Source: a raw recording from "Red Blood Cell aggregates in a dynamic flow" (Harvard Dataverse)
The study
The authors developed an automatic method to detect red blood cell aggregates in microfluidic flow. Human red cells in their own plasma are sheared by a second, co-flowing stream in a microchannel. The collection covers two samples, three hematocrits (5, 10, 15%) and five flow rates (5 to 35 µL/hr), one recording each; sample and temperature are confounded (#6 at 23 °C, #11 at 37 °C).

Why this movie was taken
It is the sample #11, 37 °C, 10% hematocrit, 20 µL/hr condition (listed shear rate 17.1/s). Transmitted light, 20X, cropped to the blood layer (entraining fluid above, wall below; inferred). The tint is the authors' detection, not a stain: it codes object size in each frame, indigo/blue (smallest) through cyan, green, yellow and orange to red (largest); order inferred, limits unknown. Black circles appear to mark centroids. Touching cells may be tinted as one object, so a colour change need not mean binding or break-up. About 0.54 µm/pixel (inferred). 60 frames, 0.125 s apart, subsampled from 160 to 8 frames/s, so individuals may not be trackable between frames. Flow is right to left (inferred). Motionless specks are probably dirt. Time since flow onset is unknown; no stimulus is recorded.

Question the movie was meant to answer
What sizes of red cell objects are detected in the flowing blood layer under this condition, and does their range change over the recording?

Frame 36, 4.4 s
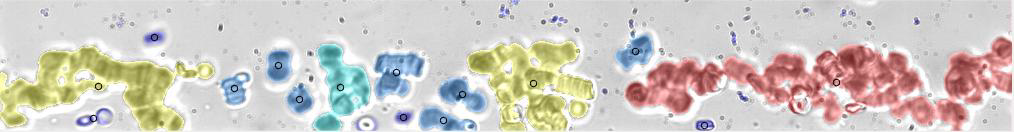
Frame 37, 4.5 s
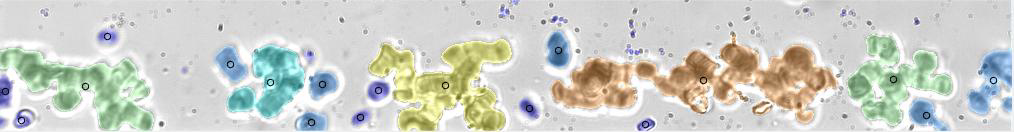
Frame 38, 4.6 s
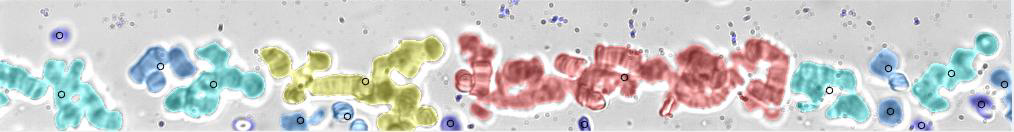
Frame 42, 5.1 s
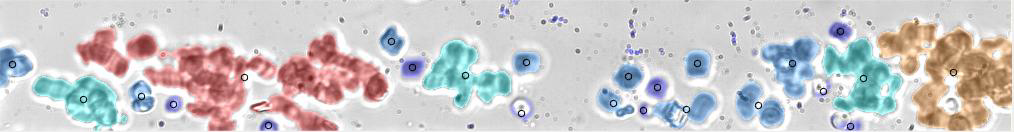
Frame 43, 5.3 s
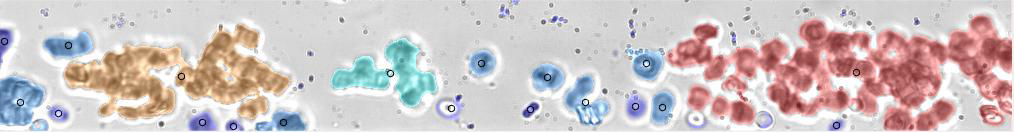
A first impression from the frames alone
A thin cell probably tumbles at the network's lower edge, giving a local shear gauge. Seen: a narrow bright-centred object with a dark outline appears below the middle of the network at 4.5, 4.6, 4.8, 5.0 and 5.1 s. By eye it moves steadily at about 0.4-0.5 mm/s. Its long axis changes from tilted, to steep, to steep the other way, to nearly flow-aligned, to shallowly tilted. Inference: this is one object rotating by roughly 140 degrees in about 0.5 s, in the sense expected if fluid farther from the wall moves faster. Established: a free disc in shear rotates at a rate set by local shear, whereas a cell bonded to a network turns with the network. Independent rotation would mean that an object tinted as part of the network at 4.6, 5.0 and 5.1 s is not firmly attached. That would be a direct test of adhesion that needs no separation event. The notes do not describe it.

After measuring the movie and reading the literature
Loose red cell tumbles beside a cell cluster
One thin red cell, which the software counted as part of a large cell cluster in five of seven frames, turned over by itself as it travelled under the cluster, as a loose disc would in sheared fluid; the movie does not show that it was ever attached.

What could not be tested comes first. Whether the cell is bonded at moments between frames, and whether it is one cell throughout, needs the 160 frames/s original. Comparison with the lobes it seems to touch was tried and failed. The behaviour did not repeat cleanly in any of four other movies.

What is seen: below the big network of frames 36-42 travels a thin, bright-centred, dark-rimmed cell that the detection tints as network in five of seven frames and as separate in two. It advances 99 px per frame on a nearly straight track. Its long axis turns one way, 22, 60, 112, 152 and 164 degrees in five clean frames; by eye from about 8 to 190 over seven, though the automatic angles disagree in the two end frames. It turns fast when steep and slowly when flow-aligned, the signature of an elongated body in shear. A Jeffery fit gives 10.3 ± 0.6 per second with chi2 1.5, against 25.6 for steady rotation; none of 1,500 random sequences fits as well.

A second cell, clearly free and nearer the wall, turns 226 degrees in 0.625 s, giving 15-17.5 per second. The speed difference between the two cells gives 16.5; that to a rouleau above gives about 4. So for two cells in one movie rotation agrees roughly with local shear, if all lie at similar depth, which is unknown.

The adhesion claim is weaker. The rouleau turns about 10 degrees per frame while the cell turns 40-51, so the cell is not locked to that part. But some neck and edge patches peaked at 30-60 degrees, so turning with a direct neighbour in single steps remains possible. In frames 39-40 the cell is visibly apart. A test of adhesion "that needs no separation event" is therefore not demonstrated: separation is seen, and attachment never was.

Projection could have produced the apparent membership: cells at different depths overlap in this view, and the authors' companion paper PMC6053157 warns that this affects detected size. Sampling every twentieth frame could hide swaps or half-turns, but the latter need 42-59 per second of shear. The tint and centroid circles are overlays and do not create the turning outline. Projection may exaggerate it.

The mechanism is known: red cells flip as near-rigid bodies at low shear (PMC8767062). What is left is one instance beside an aggregate and an untested idea for checking aggregate detection. I rate it modest.

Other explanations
1. Different objects in successive frames: about 5%. Against: straight constant-speed track, same look, no competing thin bright object near the predicted place; 0 of 1,500 random angle sequences fit as well. Not excluded without the full-rate movie.

2. Same object, aliased by half-turns: about 3%. An extra half-turn per step needs about 59 /s and the reverse sense about 42 /s (inference), against 4-17 /s estimated here.

3. Attached for part of the time, hinged, or turning with its direct neighbour: about 12%. Against: gap in 39-40; little turn of the rouleau. For: apparent contact in 36-38 and 41-42; neighbour rotation not measurable; some neck and edge patches peak at 30-60 deg.

4. Out-of-plane change of view adding to the apparent turn: possible. Outline length stays 18-22 px, so in-plane tumbling suffices.

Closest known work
PMC6053157 (opened, passages), nearest in setting: same group, device and condition; already states that overlap in depth affects detected size. Differs: passages read have no single-cell rotation and no test of attachment.

PMC8767062 (opened, passages), nearest in mechanism: single red cells at low shear tumble or flip like rigid bodies. Differs: isolated cells, high-viscosity medium; not used to judge cluster membership.

PMC8830520 (not opened, abstract): generalised Jeffery orbits for deformable cells, in simulation.

Left as new: one instance beside an aggregate, and the idea of using rotation to question a cell's assignment. Classic work on rotating red cells and rouleaux (Goldsmith and others) is remembered only; searches did not return it.

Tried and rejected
- Band-wise cross-correlation as velocity profile: multi-peaked and not monotonic in height.
- Patch matching with rotation over the network: displacement scatter too wide. Positive control on the object: the wide search got the wrong displacement in 36; the restricted search gave 20, 30, 60, 30, 20, 10 deg, right sense, within about 10 deg of the measured steps. Large lobes: low, inconsistent scores, not measurable.
- First Jeffery fit failed through wrong unwrapping of frames 36 and 42; repeated with the conflict stated.
- Striped stack in frames 42-49 and thin cells in 10H_Q7_5: viewed, too often touching others to measure.
- Automatic tracks in four other movies: no clear excess of sense.

